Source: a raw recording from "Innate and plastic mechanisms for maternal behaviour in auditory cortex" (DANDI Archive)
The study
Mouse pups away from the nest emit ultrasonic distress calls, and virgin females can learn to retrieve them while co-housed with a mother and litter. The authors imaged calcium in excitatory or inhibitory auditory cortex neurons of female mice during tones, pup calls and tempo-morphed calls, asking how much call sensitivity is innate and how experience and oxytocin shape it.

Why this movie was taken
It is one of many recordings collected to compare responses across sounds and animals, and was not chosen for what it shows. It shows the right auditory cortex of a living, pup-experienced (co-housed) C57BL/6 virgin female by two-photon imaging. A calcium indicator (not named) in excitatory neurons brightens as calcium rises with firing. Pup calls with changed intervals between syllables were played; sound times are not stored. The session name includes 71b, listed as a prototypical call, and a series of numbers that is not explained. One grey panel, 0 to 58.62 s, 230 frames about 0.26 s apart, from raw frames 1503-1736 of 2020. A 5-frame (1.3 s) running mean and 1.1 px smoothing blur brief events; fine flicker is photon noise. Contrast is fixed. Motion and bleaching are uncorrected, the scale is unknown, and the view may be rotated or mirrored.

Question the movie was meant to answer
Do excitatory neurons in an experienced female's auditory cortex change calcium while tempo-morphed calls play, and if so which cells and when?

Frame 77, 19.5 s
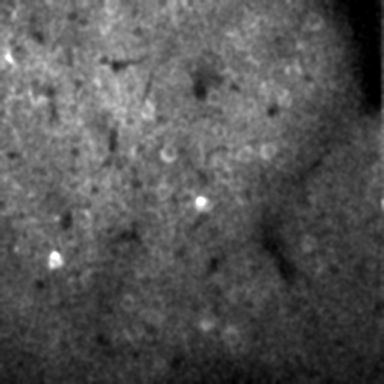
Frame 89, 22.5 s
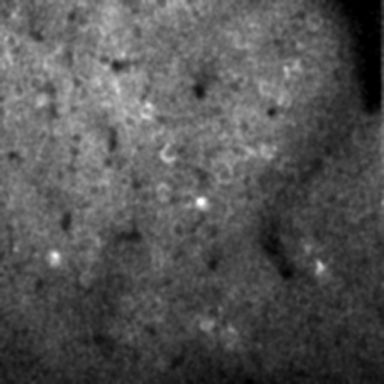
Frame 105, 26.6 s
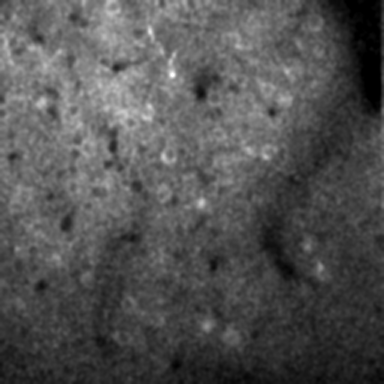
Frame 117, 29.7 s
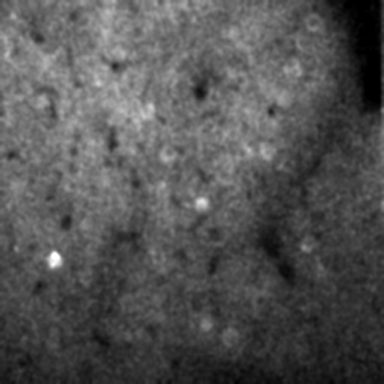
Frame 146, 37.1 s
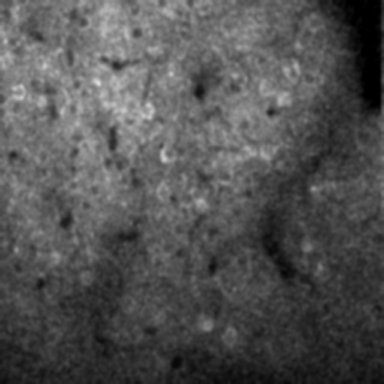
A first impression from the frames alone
The two co-active neurons change their relative drive from burst to burst. The pair always bursts together, but the balance differs. Both are intense near 20 s. The lower soma dominates near 29.7 s, when the central cell is only moderately bright. Near 51.7-55.5 s the central cell dominates and outlasts the lower one. A single shared input with fixed gain would scale both cells alike, so each cell probably weights different inputs within a common ensemble. If different tempo morphs or syllables preceded the bursts, this could reflect different tempo preference. Spontaneous or arousal-linked input could also do it. Clipping hides the true peaks, but the inequality near 29.7 s does not depend on it.

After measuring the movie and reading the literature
Two co-active cortical neurons: one burst breaks balance
Two brain cells in a mouse's hearing cortex usually brighten in similar proportion, but in one of four shared bursts the second cell was about three times stronger relative to the first, which looks like ordinary cortical variability and cannot be linked to particular pup calls because sound times were not stored.

The clip holds only four shared bursts and no sound times, so tempo preference, the most interesting reading, cannot be tested.

Two bright cells in the auditory cortex of a pup-experienced virgin female, one central (C) and one lower left (L), tend to brighten together. Fitting each to unclipped pixels gives L/C of 0.84 at 5 s, 1.07 at 20 s, 2.98 at 29-33 s and 0.65-0.95 at 50-58 s. One burst of four therefore stands out. C is similar at 5 and 30 s, about 600 and 510 units, while L is about 500 and at least 1500. Across twelve template pairs the change is 2.3 to 4.3-fold, 2.5 to 3.7-fold after registration, and it survives decay correction.

The other parts of the observation are weaker. The pair does not always fire together: correlation is 0.82, and L has small events at 40 and 43 s with little in C. C's peak dominance near 51 s is not firm, because the ratios overlap those at 5 and 20 s. C does outlast L there (decay 3.7 against 2.3 s).

Artefacts do not easily explain the 30 s burst. C is unclipped, clipping can only understate L, and the five-frame mean treats both cells alike. Lateral movement is under 1.5 pixels, and tissue around C looks normal. C's shape matches its 5 s shape early in the burst but shifts later, so a small focus change is not excluded. The clip is 230 frames from a 2020-frame recording; bursts outside it are unseen.

One shared input with a fixed gain does not fit that burst. Three of four bursts are, however, broadly consistent with roughly fixed gain. Different input weights are a fair inference, but inhibition, adaptation or excitability would look the same. Other cells also join some bursts and not others, so the pair sits within changing groups.

Such imbalance is not special to this pair. With the same criteria, co-active pairs ranging at least 2.5-fold appear in all five other movies: 27/35, 26/51, 2/2, 3/4 and 6/9 pairs, and 4/8 here. No noise null was run for those, and C and L could not be followed because the other EV86 movies show a different field.

The source paper could not be opened. The nearest paper read, PMC12685297, states that repeated identical sounds recruit differing auditory cortex ensembles; shared gain alone also falls short in visual cortex (PMC4534383). This is a modest, real example of ordinary variability.

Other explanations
1. Axial focus or compartment shift dimming C at 30 s, about 10%. For: C's bright spot moves about 2 px and its shape match falls late in that burst. Against: surrounding tissue unchanged; early in the burst C's shape matches 5 s (r 0.88) while L/C is 2.78 against 0.92. Lateral registration leaves the fold at 2.52-3.70. No z-stack, so not excluded.

2. Clipping, averaging or display, under 3% for the 30 s burst. Clipping can only understate L. The 5-frame mean is linear and applies equally to both cells; areas agree (2.58-3.67). It does limit the 50 s comparison.

3. Cell-specific history (adaptation, indicator nonlinearity) under one shared input, about 20%; overlaps with the best explanation. For: C had the longer tail after 20 s. Against: C was back near baseline by 28 s. Deconvolution with one decay constant keeps the excess but does not test adaptation.

4. Different tempo preference, about 5%. Compatible, untestable.

5. Spontaneous or arousal input, not separable from sound drive; a uniform gain alone would not change the ratio.

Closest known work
Nearest: PMC12685297 (opened at passages). Mouse auditory cortex two-photon imaging; repeated identical sounds activate differing ensembles, treated as established (citing Bandyopadhyay 2010, Bowen 2020, Francis 2018, 2022). Same: co-active cells take part unequally from event to event. Different: tones with known times, holographic stimulation, no pup calls, no pair ratio. What is left as new: only this one pair's numbers.

PMC4534383 (opened at passages): visual cortex variability is captured by a shared multiplicative gain plus an additive offset with cell-specific coupling. Same: a single common gain is not enough. Different: visual cortex, spike recordings, known stimuli.

PMC4697675 (opened): abstract modelling discrete activity states in auditory cortex; about population patterns, not pair ratios.

PMC13321355 (opened at passages): brain-wide pup-call responses; not this measurement.

PMC7893178 (abstract only): coordinated ensembles in primary auditory cortex compared with their member neurons.

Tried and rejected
- 40-frame (10.24 s) stimulus grid, suggested by onsets near 19, 29 and 50 s. Tested in six movies: main movie vector strength 0.03, p 0.90; p 0.005 only in rec_15980636, strength 0.10 and another phase. The period was my guess, so failure does not show the activity is spontaneous.
- First pair scan missed the C-L pair itself, so its null was discarded. The revised scan finds C-L, fold 3.4. Restricting to events of at least 0.2 of maximum in both cells gives the counts reported, but these pairs were not compared with a noise null and may include processes.
- Skirt pixels as unclipped proxy: noisy and contaminated.
- Exact C amplitude at 50 s: depends on template, not claimed.
- My earlier 'rank inversion' between 20 and 50 s: peak ratios overlap across templates, so it is not used as evidence.
- Deconvolution at the 0 s event is undefined or unreliable because the clip begins mid-decay.

